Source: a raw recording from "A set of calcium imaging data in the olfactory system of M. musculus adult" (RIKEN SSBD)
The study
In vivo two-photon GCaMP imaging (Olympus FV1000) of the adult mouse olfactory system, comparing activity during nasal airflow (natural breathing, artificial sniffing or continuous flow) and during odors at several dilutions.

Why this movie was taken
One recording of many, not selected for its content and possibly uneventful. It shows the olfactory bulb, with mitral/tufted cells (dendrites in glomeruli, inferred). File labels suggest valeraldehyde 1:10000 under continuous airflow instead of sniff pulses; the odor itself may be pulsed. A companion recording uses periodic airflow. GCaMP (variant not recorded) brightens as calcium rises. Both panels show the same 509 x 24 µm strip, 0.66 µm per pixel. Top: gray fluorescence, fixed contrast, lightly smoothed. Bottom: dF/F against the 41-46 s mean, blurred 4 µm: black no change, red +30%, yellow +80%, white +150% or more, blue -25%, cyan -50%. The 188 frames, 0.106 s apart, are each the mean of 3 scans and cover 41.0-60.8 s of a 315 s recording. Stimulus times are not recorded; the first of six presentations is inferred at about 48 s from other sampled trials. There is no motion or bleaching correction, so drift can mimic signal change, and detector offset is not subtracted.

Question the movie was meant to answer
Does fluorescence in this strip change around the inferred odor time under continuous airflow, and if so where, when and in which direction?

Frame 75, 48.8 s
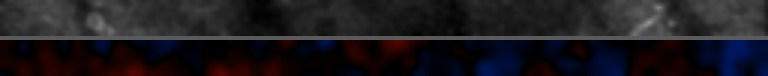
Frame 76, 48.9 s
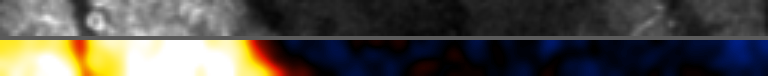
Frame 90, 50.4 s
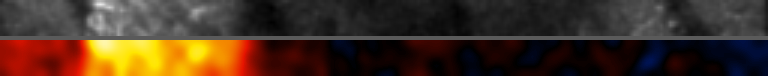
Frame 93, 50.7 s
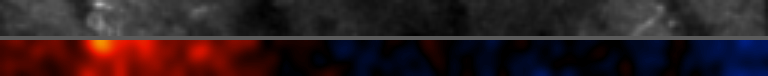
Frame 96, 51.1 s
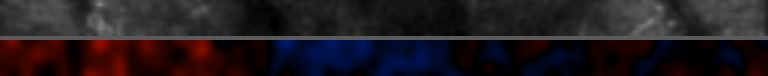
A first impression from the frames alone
A sub-glomerular domain beside the ring-shaped cell appears to switch on late and switch off late. Seen in frames: in the first response frame (48.9 s) the patch around the ring-shaped cell is less raised than the dendrites just beyond it. The thin upright process at the patch border is not conspicuous then, but is by 49.5 s. During shutdown (50.4-51.2 s) the order reverses: this patch and the upright process keep the most signal, and at 51.2 s the raised zone still ends abruptly at that process. The notes describe only the slow shutdown of one short process, not a bounded domain with a weak onset. Established knowledge: thick processes and somata take up and clear calcium more slowly than fine dendrites, and receptor-axon and dendro-dendritic subcompartments exist within glomeruli. Inference: either a slow-filtering soma and primary-dendrite cluster, or cells recruited second (for example by external tufted cells) that fire longer than directly driven dendrites.

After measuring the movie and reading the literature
Cell-rich glomerulus edge follows odor more slowly
In one odor-responding glomerulus of one mouse, seen in two recordings, a patch about 25 µm wide around a cell body brightens slightly more gradually and dims more slowly than the rest of that glomerulus; the cause is not settled.

Not testable from these files: which cells make the signal, whether they fire longer or clear calcium more slowly, and whether presentations 2-6 or another glomerulus show the same. The evidence is one patch in one animal, seen once in each of two recordings.

In this strip a glomerulus responds strongly at 48.9 s. Its left edge holds a ring-shaped cell, a short process above it, a tail and a thin upright process. The first reader saw this patch come on weakly and go off last.

'Switches on late' is too strong. No part of the glomerulus shows signal in the frame before, and all rise in the same frame. The dull colour of the patch in that frame is mostly its higher resting brightness. Scaled to its own peak, it does lag: 8 of 8 blocks, and 9 of 9 in the companion, fall below the median of the rest. Only 4 of 8 in the main movie fall outside the range of the rest; 8 of 9 do in the companion.

'Switches off late' is firmer. Late signal exceeds every block elsewhere in 7 of 8 and 8 of 9 blocks, and the dip between the two surges is shallower in the same counts. Part of this belongs to a gradient over the whole glomerulus; 6 of 8 and 7 of 9 blocks exceed that trend. The delay to 20% differs by only about 0.1 s.

Is it a domain? Here the evidence conflicts. The maps suggest separate bright structures, yet pixels between them are just as slow. Onset steps at the upright process in both recordings; the late border is clear in the main movie and weak in the companion. The striking edge at 51.2 s is about two baseline standard deviations and within the baseline range.

The trace is late both up and down, which a shared signal with a saturating indicator cannot give. A neighbour-plus-slow-copy sum fits better than one slow filter, with similar weights in both recordings. It still fails for the upper process and transfers badly for the ring cell. I favour slowly clearing soma and thick dendrites mixed in depth with fast tuft (0.55), an inference. Longer firing (0.25) would look the same.

Sister tufted cells are known to differ in timing from each other and from their glomerulus (PMC6597857). What remains is a repeatable small kinetic difference over a patch, in one example. The source paper could not be opened.

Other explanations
1) Longer or later firing of particular cells (tufted, external tufted or juxtaglomerular). For: sister tufted cells in one glomerulus differ in onset by SD 45 ms (PMC6597857); equally consistent with the fits. Against: nothing here excludes it; no specific evidence for it either. About 0.25.
2) A bounded subglomerular compartment. For: tissue between visible structures is as slow as the structures, and onset steps at the upright process in both recordings. Against: shared start frame, late border weak in companion, and a gradient of late signal across the whole glomerulus. About 0.12.
3) Display or measurement artefact as the whole cause (resting level, clipping, smoothing, offset, different depth of tissue in focus). For: resting level explains most of the first-frame colour contrast; 3-scan averaging and smoothing blur timing and borders. Against: difference survives absolute dF, unclipped pixels and peak normalisation, and repeats. About 0.08.
4) Static indicator saturation of one shared time course. Against: at the same neighbour level (0.55) the patch is 0.46 on the rise but 0.74 on the fall; companion at 0.68: 0.59 and 0.87. Slow or uneven indicator kinetics is not excluded and belongs with the best explanation.

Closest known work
Nearest opened: PMC6597857 (passages read): mouse bulb, GCaMP6f; sister superficial tufted cells of one glomerulus differ from each other and from glomerular neuropil in onset, time to peak and duration. Same: within-glomerulus timing diversity, soma vs neuropil. Differs: somata and inhalation-triggered averages. Left over here: a slow patch that includes tissue between visible processes, n = 1.
PMC9795003 (passages read): cultured hippocampal neurons, Fura-2; calcium rises first in dendrites, later in central soma and nucleus. Same: slower rise in large compartments. Differs: cell type, dye, stimulus.
PMC3578271 (passages read): odor-responsive juxtaglomerular cells close to the glomerular border. Same: location. Differs: Ca-sensitive dye, no such kinetic comparison in the passages read.
PMC5890244 (abstract only): sister mitral/tufted cells of the M72 glomerulus respond with diverse timing.
PMC8059884 (opened, keyword search had no match; abstract): diverse glutamate dynamics onto mitral/tufted dendrites.

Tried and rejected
Single slower filter: not a full account (a check BIC; a check rms 2.4/1.9 vs 1.2/0.9), though better than no filter. 'Discrete structures only': I held this first from the maps; pixels between structures proved equally slow, so it was dropped. Static saturation curve: rejected. Motion: at most 0.15 px. Resting brightness: explains most of the first-frame colour contrast, not the normalised lag. Raster timing: the gradient runs along rows (0.50 to 0.59 main, 0.65 to 0.71 companion), and patch and neighbour share rows. Converting the lag to about 25-50 ms assumes that this gradient is the scan clock; the early-decay gradient agrees in main (0.45 to 0.41) but is nearly flat in companion (0.34 to 0.33), so the figure is rough. An early fit that left out the first frames predicted too slow an onset. Could processing produce it? Three-scan averaging and smoothing cannot reverse the order between rise and fall, but can blur soma signal into nearby pixels and soften the border; fixed contrast clips the peaks; the excerpt holds one of six presentations.

